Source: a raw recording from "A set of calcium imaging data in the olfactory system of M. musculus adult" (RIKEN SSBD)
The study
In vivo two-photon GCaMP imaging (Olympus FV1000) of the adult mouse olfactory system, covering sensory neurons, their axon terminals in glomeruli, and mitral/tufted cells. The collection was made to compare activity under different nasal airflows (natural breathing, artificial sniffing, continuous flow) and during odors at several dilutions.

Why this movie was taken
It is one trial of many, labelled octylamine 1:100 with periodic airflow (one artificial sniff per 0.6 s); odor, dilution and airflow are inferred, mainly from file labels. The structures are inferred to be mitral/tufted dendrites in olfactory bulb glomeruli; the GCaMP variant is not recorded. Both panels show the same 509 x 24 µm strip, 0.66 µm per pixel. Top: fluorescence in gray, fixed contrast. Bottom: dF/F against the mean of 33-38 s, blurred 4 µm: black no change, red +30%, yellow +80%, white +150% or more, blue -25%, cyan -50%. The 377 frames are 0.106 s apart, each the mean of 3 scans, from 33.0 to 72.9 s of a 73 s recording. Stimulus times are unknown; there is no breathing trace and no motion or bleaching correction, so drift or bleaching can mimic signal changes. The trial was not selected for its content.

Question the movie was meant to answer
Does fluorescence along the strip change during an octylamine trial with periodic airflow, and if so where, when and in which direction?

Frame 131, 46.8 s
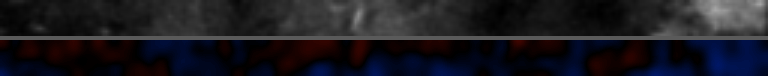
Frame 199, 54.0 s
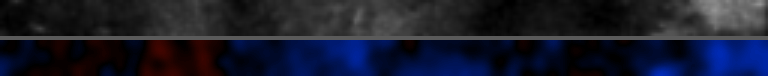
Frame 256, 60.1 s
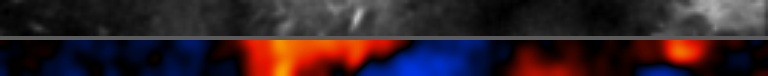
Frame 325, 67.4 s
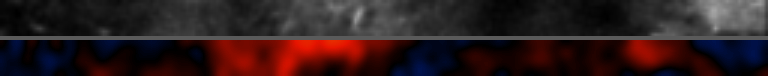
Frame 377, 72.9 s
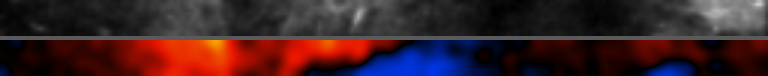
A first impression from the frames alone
The flank of the brightest tuft is excited by odor but escapes the undershoot. Seen: during odor the flank brightens with the core. In the inter-sniff trough at 60.1 s the core is back near its mean, but a spot on the flank beside the dark gap stays clearly raised. From 61.4 to 66.0 s the core is far below its mean while adjacent flank tissue is above it, with a sharp border. Inference: the undershoot is not uniform across the odor-excited tissue. This weakens accounts in which all these dendrites share loss of input, calcium extrusion or adaptation. The flank may be a second glomerulus, a separate subcompartment, or juxtaglomerular dendrites with slower clearance and less inhibition. The earlier notes treat the tuft as one unit.

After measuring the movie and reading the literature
A spot beside a glomerulus clears calcium slowly
When an odor delivered with artificial sniffs stops, the brightest patch in this strip of mouse olfactory bulb dims below its resting level for several seconds, while a spot of roughly 10-15 micrometres on its edge fades several times more slowly and stays above rest, which was seen in both sniffed-odor recordings opened and probably hides a small dip of its own instead of showing that it escapes one.

First, what could not be shown. No focus stack, cell label or stimulus trace exists, so identity and mechanism are untested; and the test of true "escape" came out mostly against it.

What is seen: in one field, one bright tuft drops to 0.56 of rest after odor, while a spot on its left flank remains 25% above rest. This happens in 2 of 2 periodic-airflow trials, at the same pixels (slow-component maps r 0.97), and in 0 of 2 continuous-airflow trials, where odor drives the core only briefly and the flank dips too. The flank builds up over three or four sniffs and then falls with a time constant of about 0.6-1.0 s, against under 0.2 s in the core. Slower flank decay after the first odor peak is visible in all 4 trials.

Processing is unlikely to have made this. Each frame averages 3 scans (0.106 s), which limits the core constant but treats core and flank alike. Smoothing mixes core into flank, which would push the flank down, not up, after odor. Sign and timing are in the gray panel, not only the color map. Drift predicts +0.6 where +8.4 is seen. A focus shift could add the sustained pedestal; it could not easily give the decay.

The interpretation is partly supported. Tuft and flank are not one kinetic unit, so one shared clearance process does not describe both. But an undershoot in the flank may be masked. Nearby dim tissue rises at odor onset and stays up in all 4 trials. Adding that rise to a dip proportional to the core's comes within 1-3 units of the flank by 64 s; only the earlier slow decay clearly exceeds it. In favor of sparing, flank sniff amplitude falls less than the core's, though the gap and foot also barely fall. I had argued that the flank is silent at rest; a same-column control shows two- to five-fold more resting sniff signal there than three rows below, so I withdraw that. Causes of the core's undershoot are not discriminated. The border is graded over 16 um.

The likeliest reading, inferred, is a slow-clearing juxtaglomerular or tufted soma or thick dendrite. The nearest opened paper, PMC6597857, reports kinetic diversity among cells of one glomerulus; PMC4219419 reports slow decays in glomerular-layer interneurons. The remaining novelty is the rim spot staying above rest beside an undershooting tuft: a new case of a known kind, modest in interest. The source paper was not found.

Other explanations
(a) Same-tuft subcompartment truly spared from suppression, about 10%: sniff amplitude is reduced less in the flank than in the core; against, levels by 64 s fit pedestal plus proportional dip to within about 1-3 units and the flank dips in both continuous trials. (b) Second small glomerulus with slower kinetics, about 12%: fits an odor-driven tile; area only 139-186 um2 in plane, but the 24 um strip may cut a larger body. (c) Axial movement at odor onset, about 13%: could make the sustained rise at cols 211-215, present in 4 of 4 trials; against it as the whole effect, the flank decays exponentially and the foot 5-10 um away is unchanged (64.6 and 64.9). (d) Lateral shift of the steep edge, under 3%: gradient fit fails. (e) Indicator decay or core bleed alone, about 2%: the core in the same frames decays within 0.2 s. Loss of input, adaptation, extrusion and inhibition as causes of the core undershoot cannot be separated here.

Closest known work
Nearest: PMC6597857 (opened), artificial inhalation with two-photon GCaMP6f; sister superficial tufted and periglomerular somata of one glomerulus differ in time to peak and duration, and rim somata show in response maps, not at rest. What is left as new: a rim spot whose slow decay keeps it above rest while the adjoining tuft undershoots (2 of 2 periodic trials, one field); not found in the passages read. PMC4219419 (opened): glomerular-layer interneuron decays slower and more heterogeneous than tufted cells'; not compared with a tuft's undershoot. PMC3578271 (opened): responding juxtaglomerular cells cluster within 20 um of their glomerulus; synthetic dyes. PMC8059884 (opened): glutamate responses that return slowly after odor, differing between glomeruli; no subglomerular split seen. PMC5890244 (opened): sister mitral/tufted cells differ in timing; spikes, first sniff. PMC4585128 (not opened; abstract opening): habituation from reduced peripheral input.

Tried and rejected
Flank as scaled core: rejected. Lateral shift: rejected. Sharp functional border: weakened. My own "flank silent at rest, only bleed-through": withdrawn after a same-column control. Flank-specific late elevation: not shown; pedestal plus proportional dip comes close by about 64 s. "Undershoot depth follows resting sniff amplitude": r -0.95 and -0.93 in the right end but 0.14 and 0.27 in the middle glomerulus, and not separated from plain brightness, so not used as a rule. Generality: left edge of the middle glomerulus has higher trough/peak ratios (0.31-0.34 against 0.16-0.20) but mostly returns by 61.0-61.3 s, not a second clear example. Single-exponential fits of the core shift with window (0.06-0.14 s in main) because of its recovery; flank fits have wide errors in short windows. Offset fits in continuous trials are unconstrained and unused. A check failed. Not runnable: raw 28 Hz frames, focus stack, cell labels, stimulus trace.

